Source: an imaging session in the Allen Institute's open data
# A motor cortex neuron that bursts when the mouse licks the spout it has just emptied

After a mouse has drunk its drop of water, it often goes on touching the dry spout, with single licks about a second apart or with short runs. In this session, one neuron in the upper layers of motor cortex often burst with those licks and was comparatively quiet during the licking that collected the water. It was also the neuron that the experimenter had wired to the reward.

The match was awkward. The task paid for activity during a trial and demanded silence between trials, yet the cell did most of its bursting between trials, holding up the next reward. The mouse nevertheless won 164 trials in a row, because the trigger level was so low that almost any activity would do. Over half an hour, bursts seemed to become more common at the moment when they were useful. Then the cell dimmed and quietened, and the mouse began to fail.

## The circuit and the task

Layer 2/3 of motor cortex combines sensory and other long-range input with local recurrent activity, and feeds the deeper layers that command movement. A brain–computer interface tests how flexible this layer is by making reward depend on one chosen cell, the conditioned neuron. In published work with this task, mice raise that cell's activity within tens of trials while most surrounding cells change little (Daie et al., 2026, preprint).

Here, 19 hand-picked cells were followed for 36 minutes, 125 µm deep in the primary motor cortex of one female mouse. Four of them were only 3 to 5 µm across and may be dendrites or the edges of cell bodies. The mouse carried the red calcium indicator jRGECO1a under the Thy1 promoter, which labels pyramidal neurons and gives fast signals that halve in under 0.2 s (Dana et al., 2018). It was also bred for genetic access to noradrenaline neurons, but no signal here is identified as theirs. Its earlier training is unknown.

Each trial began with the spout withdrawing and a tone. Whenever the conditioned neuron's brightness exceeded a fixed threshold, the spout stepped closer, about a quarter of a second later, and it stepped faster the brighter the cell. Nine steps within ten seconds brought it into position, and a lick released water. After two seconds for drinking, the cell had to stay below threshold for half a second, and the next trial began 1.3 s after that lull. No lull was required after a failure. The mouse won 191 of 203 completed trials.

Activity is given below as percent fluorescence above each cell's own slowly changing baseline. A burst means a peak of at least 40%.

## The conditioned neuron follows licks made after the drink

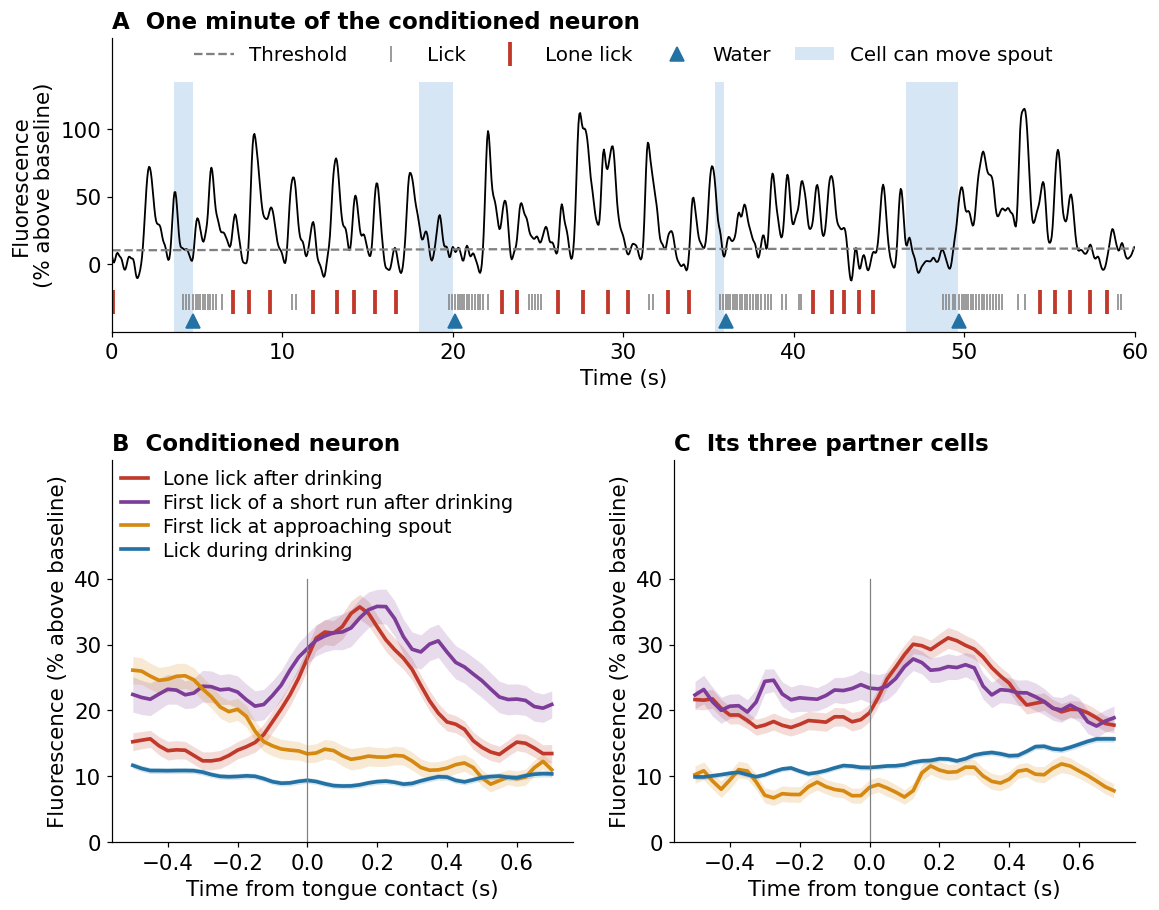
Drinking was a run of six or seven licks per second that typically lasted 2.3 s. Afterwards the mouse made 260 lone licks over the session, each at least half a second from any other. Panel A shows a minute that was especially rich in them.

Around a lone lick the conditioned neuron rose from 14% to 32% above baseline, far more than at random moments in the same pauses. It was halfway up about 30 ms before the tongue touched and peaked 150 ms after. About three lone licks in ten came with a full burst. The lick did not have to be alone: at the start of 136 short runs on the emptied spout, mostly of two or three licks, the cell reached the same level, rising from 23% to 33% (panel B). Of the bursts that came once drinking was over, 76% coincided with a lick of either kind, against 43% expected by chance.

Licking as such did not drive the cell. It averaged only 9% during drinking, and 12% just after the first lick at an approaching spout, although that spout was dry too. Nor did the response develop during the session, since the rise with lone licks was already 23 percentage points in the first five trials. Movement of the brain is an unlikely explanation. Licks did jolt some cells' signals, but by about a third as much and for about half as long.

Three other cells were also most active after drinking, and are called its partners here. They rose with lone licks by a marginal 3 points, by 5 and by 19, the last being one of the four small ones. Together they followed the conditioned neuron by about 80 ms (panel C), though up to 50 ms of that could reflect the order in which cells were scanned. Two of them were its closest companions across the whole session, with correlations of 0.22 and 0.24, where a typical pair of cells had 0.06. One cell outside this group also rose by 5 points, peaking at contact.

In a neighbouring premotor area, most lick-related neurons respond to both single licks and runs (Giordano et al., 2023). The conditioned neuron does too, but only in one situation. A plausible mechanism is that it combines a lick-related input with one signalling that the drink is over, and bursts when the two coincide. This is a guess. In that study the movement began about 60 ms before contact, so the early rise need not be a command. The cell could equally follow a jaw or paw movement that accompanies these licks.

## Its bursts delayed reward, and winning did not require them

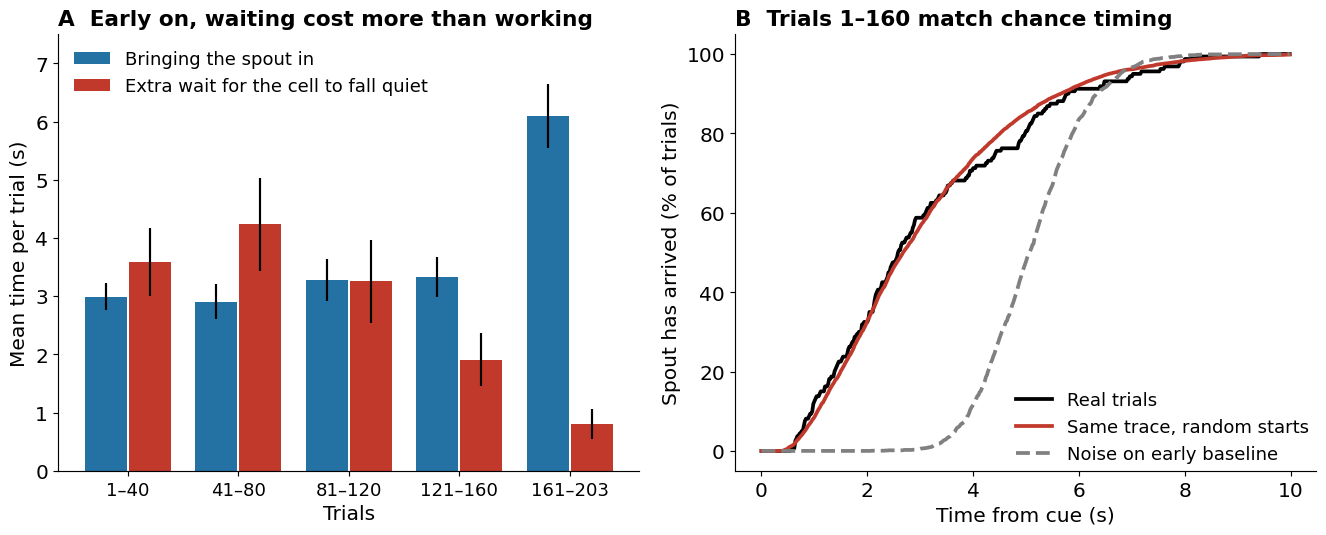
In the first 160 trials, 73% of the conditioned neuron's bursts fell between the drinking period and the next trial, when they could not move the spout. Those pauses filled about half the time. The rules inflate the share, because a burst prolongs the pause, but the cell's preference for the end of the drink also appears in fixed windows. It burst 4 times per minute during drinking and 17 times per minute in the period 2.4 to 3.8 s after water, before any new trial could start.

These bursts had a price. Over those 160 trials the mouse spent 500 s bringing the spout in and 519 s in extra waiting for the cell to fall quiet, of which image noise alone would have cost about 100 s. The longest single wait was 26 s. By licking the emptied spout, the mouse was probably postponing the next drop. The waits shrank later in the session (panel A), but the cell's gradual dimming is enough to explain that.

The unbroken run of wins, meanwhile, says little about control. Passing the recorded fluorescence through the spout's rule reproduces the real trials closely, with a typical error of 0.2 s in arrival time, so the same rule can show what would have happened otherwise. Trials started at random moments in the same recording would have succeeded 99.9% of the time, in a median of 2.7 s (panel B). The real first 160 trials took 2.6 s, and became no faster as they went on. Only 65 of them contained a burst at all.

The reason is that the threshold initially lay just 10% above the cell's baseline, while the noise from one image to the next was about 14%. Upward flickers advanced the spout, and downward ones did not take it back. A simulated cell with that baseline, that noise and no bursts won every trial, in about 5 s. Real activity halved the time, but early in the session the circuit faced no risk of losing the reward.

## Neighbouring cells divide the reward cycle

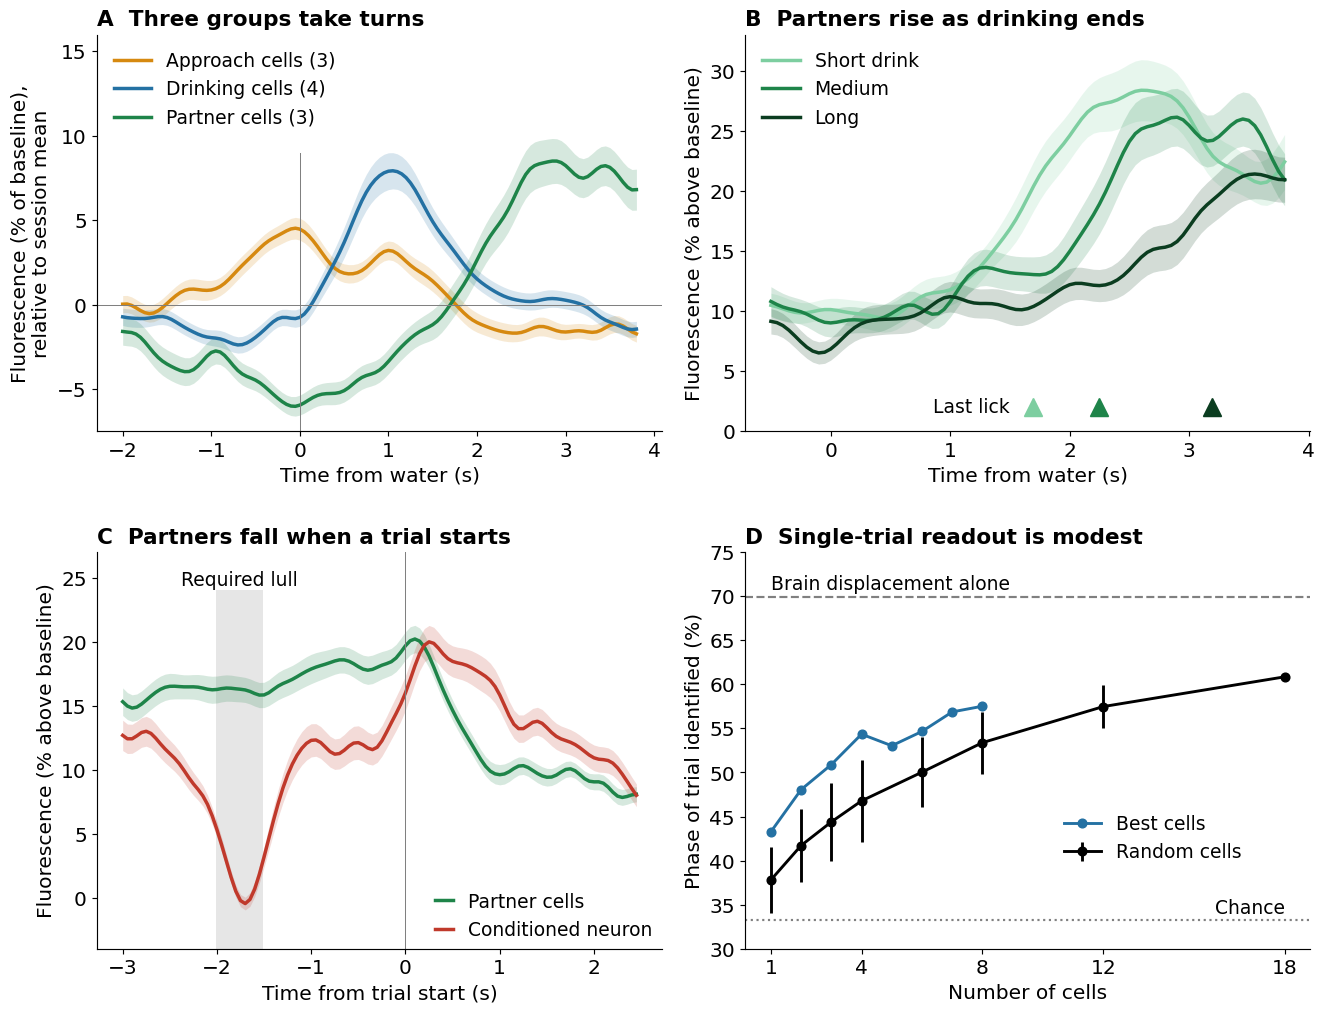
Twelve of the other 18 cells changed reliably around the time of reward, and ten of those fell into three groups that took turns (panel A). Three approach cells peaked as the spout arrived. Four drinking cells peaked about a second after the water. The three partners were at their lowest when the water came and peaked near three seconds. Of the remaining two, one was active both during and after drinking, and one dipped during drinking. These profiles were stable, with a median correlation of about 0.8 between the two halves of the session. They were also small, spanning about 4 to 22 points from trough to peak.

The groups followed different clocks. Drinking cells peaked at 1.0 to 1.1 s whether the mouse drank briefly or at length, so they seem tied to the arrival of water or the first mouthfuls. The partners tracked the end of the action. When drinking lasted 1.7, 2.2 or 3.2 s, they were halfway up at about 1.7, 2.2 and 2.7 s (panel B). At least two of the three showed this shift clearly on their own.

The partners therefore begin to rise while the last licks are still under way. Cerebellar Purkinje cells are known to ramp up before a run of licks ends (Gaffield et al., 2022), and the cerebellum reaches motor cortex through the thalamus. Such a signal could recruit these cells. So could the feel of a spout running dry, and this session cannot separate the two.

## A new trial turns the partners down while the conditioned neuron carries on

When the spout withdrew, the partners fell from 18% to 10% within about a second, and they fell on nearly three quarters of trials (panel C). This was more than the fading of their earlier response. About six seconds after water, they stood at 8% if a new trial had begun and 19% if the mouse was still waiting, although the waiting trials had started from a somewhat higher level. Fluorescence cannot show whether they were inhibited or simply lost their excitatory drive.

The conditioned neuron went from 12% in the second before a trial to 18% in its first second, and only then declined. Much of that rise may be recovery from the lull that the rules demanded, which left the cell at baseline 1.7 s before the start. It regained only its usual level after drinking, and similar lulls that narrowly failed to start a trial were followed by 17%. Whatever its source, this early activity was useful. With a burst in the first second, the spout arrived in a median of 1.3 s, and without one in 3.9 s.

Bursts during trials came without the usual company. The partners rose by 11 points around bursts between trials, and did not rise around bursts within them, even allowing for their general fall at that time.

There are two readings. The conditioned neuron may receive a second input, tied to trial start, which its partners lack. Or the mouse may go on flicking its tongue at the departing spout and miss, so that the conditioned neuron follows the movement while the partners lack the touch. The lick sensor registers only contact, so it would not see this. The cell's rise was no larger on the 27 trials in which the tongue did catch the spout as it left, but either reading allows that.

## The trial's phase is spread thinly across cells

Single cells said little about a single trial. Asked whether a given second belonged to approach, drinking or the pause afterwards, a readout tested on unseen trials was right 38% of the time from one random cell, where chance is 33%. It reached 46% with four cells, 53% with eight and 61% with all 18 neighbours, and was still climbing (panel D). The best four cells gave 54%. The information lay in which cells were active, since their average brightness gave only 36%. Sparse firing and noisy images probably both keep these figures low.

One result calls for caution. The brain itself shifted with the reward cycle, by about half a micrometre sideways, and its displacement alone identified the phase about 70% of the time, better than the cells did. Discounting everything that displacement could predict lowered the cells' score to 52%. It left the conditioned neuron's reward profile intact and the drinking cells' nearly so, but removed up to about half of the modulation in the partners and approach cells. Roughly half of the partners' fall at trial start went with it. That test is harsh, because real movement-related activity also accompanies brain motion. Still, those two groups are less secure than the conditioned neuron and the drinking cells.

## A hint of learning, then collapse

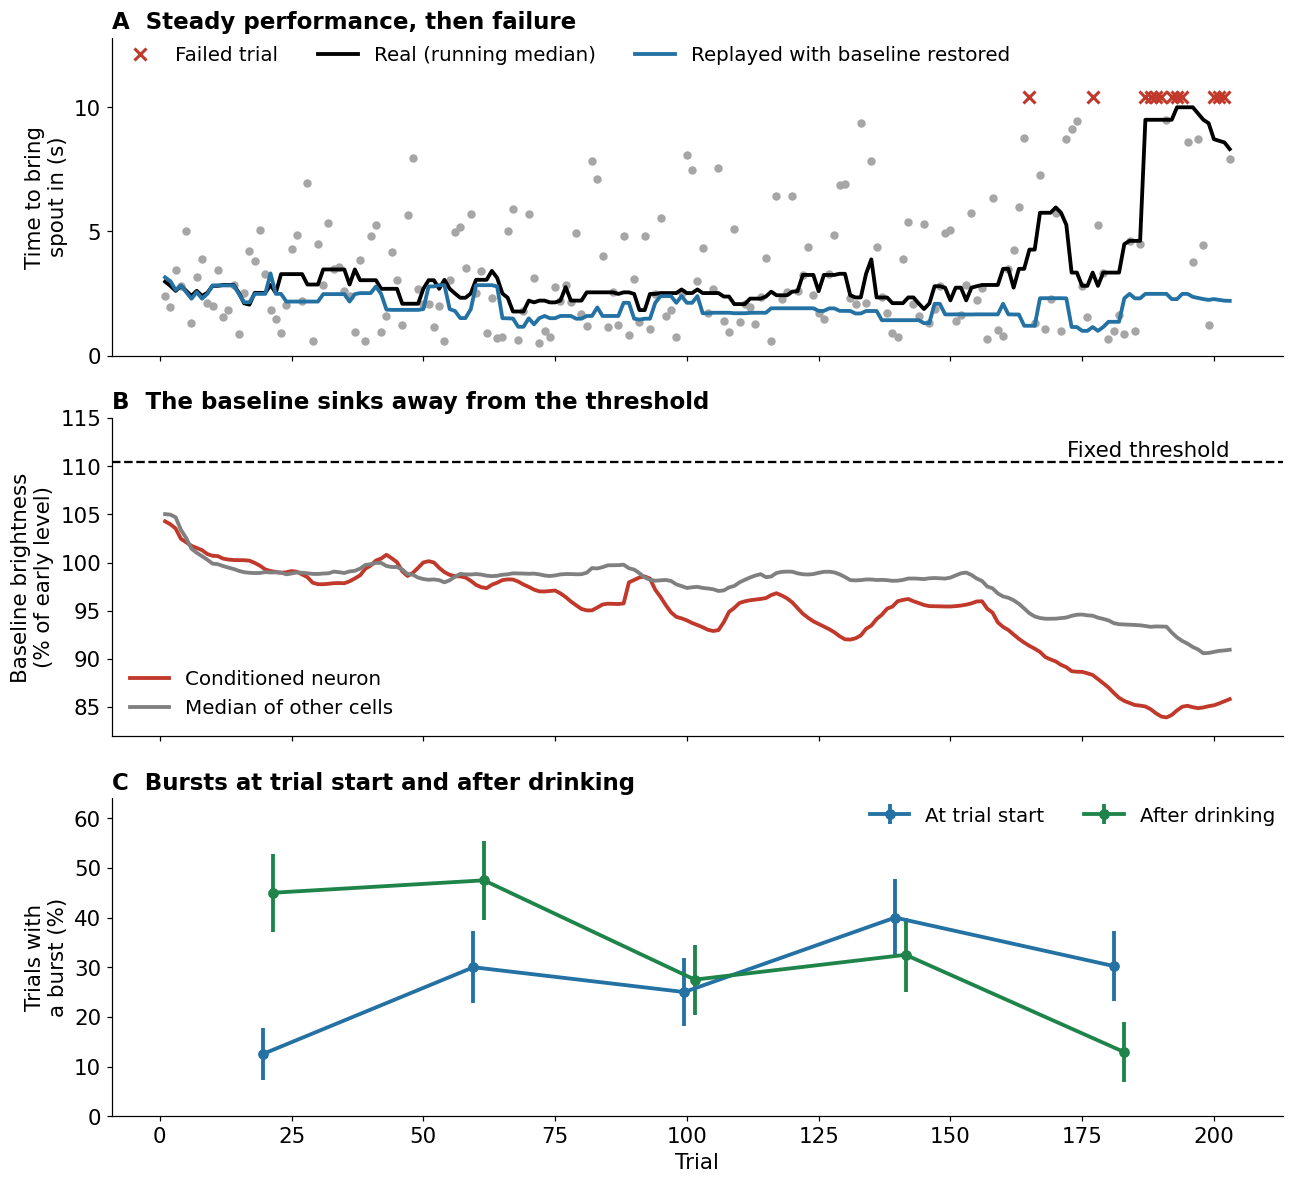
Flat performance concealed a change in the conditioned neuron. It burst at the start of 5 of the first 40 trials, and of 10 to 16 in each later block of about 40 (panel C). Its mean activity in the first second rose from 13% in the first 40 trials to 20% in the next 120, a gain that only one partner rivalled. Part of the gain was general, since the cell's average over the whole cycle rose from 11% to 15%.

The gain bought no speed, apparently because the cell's baseline was sinking away from the threshold at the same time (panel B). With the baseline held at its early level, trials 121 to 160 would have taken about 1.7 s instead of 2.6 s.

This could be learning, and strengthened input from cells active before trial start would fit the mechanism proposed by Daie and colleagues. The evidence is only suggestive, because the upward trend across the whole session was borderline (p about 0.05) and depended on what counted as a burst.

Bursts after drinking became rarer, from 45% of rewards in the first 40 trials to 13% in the last 43. That fall needs no plasticity. The mouse, perhaps less thirsty and now given shorter pauses, was also licking the emptied spout less, 1.3 times per reward instead of 3.7.

The first failure came on trial 165, and 10 of the last 18 trials failed (panel A). The mouse still took water readily. When the spout did arrive, she collected the drop in 0.08 s, no slower than at the start, although her drinks had shortened from 2.4 to 1.8 s.

Two things had changed in the cell. Its baseline had fallen by 15%, so the threshold now stood 29% above it and noise alone could no longer win. Its bursts had also dropped from about 11 to 4 per minute. Dimming was enough to turn slow trials into failures: with the early baseline restored, all 12 failed trials would have succeeded. Correcting only for the 8% dimming of the typical neighbour would have done nearly as well, with 11 succeeding.

The shared dimming suggests an optical cause, such as bleaching or drift of the tissue, although failures continued after the image shifted back into position. The partners dimmed by 14 to 23%, more than most cells, so a loss of steady firing in this group may have contributed. Failure may also have fed on itself, since it left no drink and no emptied spout to set the cell going. Late in the session the conditioned neuron reached 26% at the start of trials that followed a reward, but only 7% after a failure. With just 12 failures, mostly in runs, a lapse in arousal would explain that equally well.

## What this session adds

The firmest result is that this conditioned neuron was already tied to a behaviour when the session began. It marked licks at the spout the mouse had just emptied, alongside a few cells that come on as drinking ends. The interface was laid on top of that activity, which often got in the way of the next reward. The success rate, by contrast, mostly reflected the gap between the cell's baseline and a fixed threshold.

All of this comes from one mouse and 19 selected cells, whose signals include some light from surrounding tissue. It does not tell how common such neurons are, or whether they lie close together. It does suggest a testable idea: a mouse may learn to drive a chosen neuron by moving an action that the cell already represents to a more profitable moment.

